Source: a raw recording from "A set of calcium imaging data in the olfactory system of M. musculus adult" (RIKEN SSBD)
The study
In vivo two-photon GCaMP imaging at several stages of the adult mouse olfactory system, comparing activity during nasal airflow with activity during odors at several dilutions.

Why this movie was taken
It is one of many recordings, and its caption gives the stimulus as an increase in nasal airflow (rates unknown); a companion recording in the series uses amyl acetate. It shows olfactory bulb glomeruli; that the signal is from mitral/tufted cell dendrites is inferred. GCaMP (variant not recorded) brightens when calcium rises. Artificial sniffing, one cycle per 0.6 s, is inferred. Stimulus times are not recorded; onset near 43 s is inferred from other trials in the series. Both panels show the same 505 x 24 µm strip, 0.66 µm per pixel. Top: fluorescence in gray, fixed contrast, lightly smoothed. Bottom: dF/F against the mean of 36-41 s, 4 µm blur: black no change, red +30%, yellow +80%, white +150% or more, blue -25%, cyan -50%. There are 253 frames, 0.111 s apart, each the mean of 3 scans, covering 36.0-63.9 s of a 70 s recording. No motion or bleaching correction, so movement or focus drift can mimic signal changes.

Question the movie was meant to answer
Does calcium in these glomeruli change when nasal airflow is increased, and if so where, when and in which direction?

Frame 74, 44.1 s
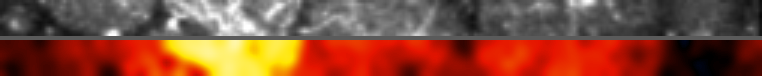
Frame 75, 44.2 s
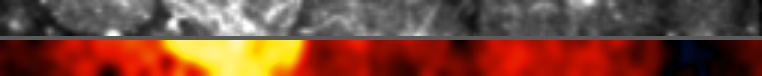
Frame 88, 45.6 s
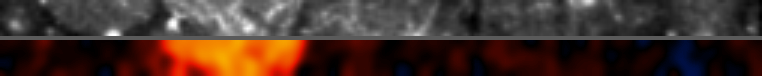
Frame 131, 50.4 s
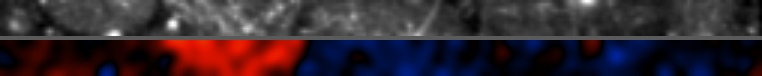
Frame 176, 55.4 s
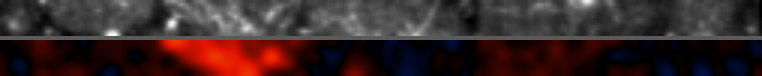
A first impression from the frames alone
Possible suppression of the near-side glomerulus begins while airflow drive continues. Seen: at 48.0, 50.3-50.4 and 52.7 s its neuropil is clearly below baseline while the adjacent fibre-rich tufts stay strongly raised. Notes: its crests fall from about +27% to +4% by 50 s and barely reach baseline near 55.4 s, below its resting crests of 6-7%. Its post-airflow depression may therefore start before offset. Inference: adapted input, presynaptic GABA, or lateral inhibition from the active neighbour. Earlier notes left suppression during airflow unproven and looked for it mainly at the opposite end. Sampled frames catch different sniff phases, so cycle averages are needed, and a sustained tissue offset could contribute.

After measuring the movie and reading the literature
Small late dip, shared with two nearby glomeruli
In one recording with stronger airflow, a smell-processing unit beside a strongly active one faded back to its resting brightness, dipped about 5% below it for two to three seconds in step with two other units, and mostly recovered before the airflow response ended; what caused the dip was not tested.

The tests that would identify a cause, namely GABA blockade, interneuron silencing, an airflow repeat and a calcium-independent focus control, could not be run. What follows concerns one glomerulus in one airflow trial.

Every glomerulus here brightens and dims with each 0.6 s artificial sniff, by about 11% either way in this one, so single frames mislead. Averaged over whole sniffs, the near-side glomerulus rises about 30% with airflow and returns to rest by 48 s (+0.3+-0.4% at 48-50.4 s). The dark images at 48.0 and 50.3 s are sniff troughs, brighter than the same phase at rest. Six of the next seven sniffs, from 51.3 to 54.3 s, fall below every resting sniff, reaching -6.6%. The dip survives all six window origins, but the last sniff before offset recovers to anything between -0.8 and -3.5% depending on origin. The larger depression, to about -21%, comes only after offset.

The dip is shared with two of four other glomerular regions: the far one (r 0.81) and the fibre-rich neighbour (r 0.78). The left glomerulus (0.26) and right end (-0.12) do not follow, and the sharing is not significant in the odor trial. Moving with the neighbour is the opposite of what inhibition from it predicts, and the part of the near side closest to it dips least; light scattered from the neighbour could give both results.

In the amyl acetate trial of the same strip the neighbour is two to three times more active. The near side falls late, to about -4 or -5%, not more than in airflow, and does not recover before offset. That is no repeat of the dip, but it is not a clean negative either. In that trial the far glomerulus falls from -8 to -17% at odor onset and returns at offset, so stimulus-locked suppression is detectable by this method.

Several measurements weaken a calcium reading. Tissue shifts by about 0.5 um with the stimulus, a bright spot stays low, fitting shift and blur reduces the dip from -5.3 to -3.6%, and a dim band dips in step (r 0.79). Axial focus could supply part of the dip.

I commit to adaptation to rest plus a slow fluctuation shared with two glomeruli, at about 65%. The site of adaptation and the origin of the fluctuation are untested. The nearest paper I opened, PMC8059884, already reports adaptation and input-linked suppression in mitral/tufted glomeruli over repeated odor inhalations. What would be new is only a small late dip during airflow. The source paper could not be read; Iwata et al. 2017 is an inference. The observation is partly confirmed; adaptation stands among the first reader's causes, and lateral inhibition or an early onset of the offset depression is not supported.

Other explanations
1. Lateral inhibition from the fibre-rich neighbour (about 10%). For: adjacency; the near side is below rest while the neighbour is up; in the odor trial it also falls late, to -5. Against: in airflow the two move together (r 0.78), not oppositely; the third of the near side next to the neighbour dips least (-2.6) and the farthest third most (-6.8), although scattered light from the neighbour could cause both results; with a neighbour two to three times more active in the odor trial the fall is no larger (-3.7 against -5.3). The last test assumes inhibition grows with the neighbour's activity, and odor also changes direct input.
2. Early start of the post-airflow depression, from presynaptic GABA or the cells' own after-effects (about 8%). For: a depression of about -17 to -21 follows offset, and drive could mask part of it earlier. Against: the mean climbs back to between -0.8 and -3.5 just before offset, then falls within about two sniffs.
3. Tissue shift, focus or bleaching as main cause (about 15%). For: an x shift of about 0.25 native pixel (0.5 um) begins near 43 s and reverses after offset; a bright spot is 5-8% low from 48 s on; correction shrinks the dip to -3.6; the dim band dips with it. Against: the shift is steady through 44-55 s; the right end (-0.1 to +0.2) and left spot (-0.3) do not dip. Axial focus cannot be excluded.
4. Sniff-phase sampling explains the 48.0 and 50.3 s frames, not the 51-54 s mean.

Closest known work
Nearest, opened: PMC8059884 (passages). Same: glutamate and calcium imaged at mitral/tufted glomeruli over repeated inhalations; adaptation is common, and suppressive calcium nearly always goes with suppressed glutamate input. Differs: odor rather than airflow, 3-4 s presentations. Left as new: only a 5% late dip during sustained airflow in one glomerulus.
PMC11908152 (opened, passages). Same: excitation and suppression in mitral/tufted glomeruli, suppression growing with excitation. Differs: odor, awake mice.
PMC4585128 (opened, passages). Same: habituation, attributed to the nose. Differs: tested with later pulses after a 30 s odor.
PMC3027679 (opened, passages). Same: nasal airflow patterns mitral/tufted activity. Differs: unit recordings in rat; no such dip in the passages read.
PMC7378796 (opened, passages). Same: sniff-locking seen with GCaMP. Differs: no dip during sustained airflow in the passages read.
PMC6367436 (not opened; opening lines). Strong lateral inhibition scarce, from a handful of unorganised glomeruli (~5%). Differs: optogenetics and electrophysiology.

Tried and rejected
Dark frames at face value: rejected for 48.0 and 50.3 s, which lie above the same-phase resting value. Lateral displacement as the full cause: rejected, registration changes the mean by about 0.4%. Loss of inhalation drive: rejected, modulation persists. Window origin: the dip survives 6 of 6 origins, full recovery does not. Field-wide dimming: rejected, since the right end and left glomerulus do not follow. Averaging and excerpting: each frame is already a mean of 3 scans and whole sniffs were averaged, which cannot make a dip lasting several sniffs; but the excerpt has only 7 s of rest, so slow drift is poorly known. The first registration script failed and was rerun as a check. Spots and gap are small and beside active neuropil, hence imperfect controls; the right end responds to odor, so it is not an inert control.

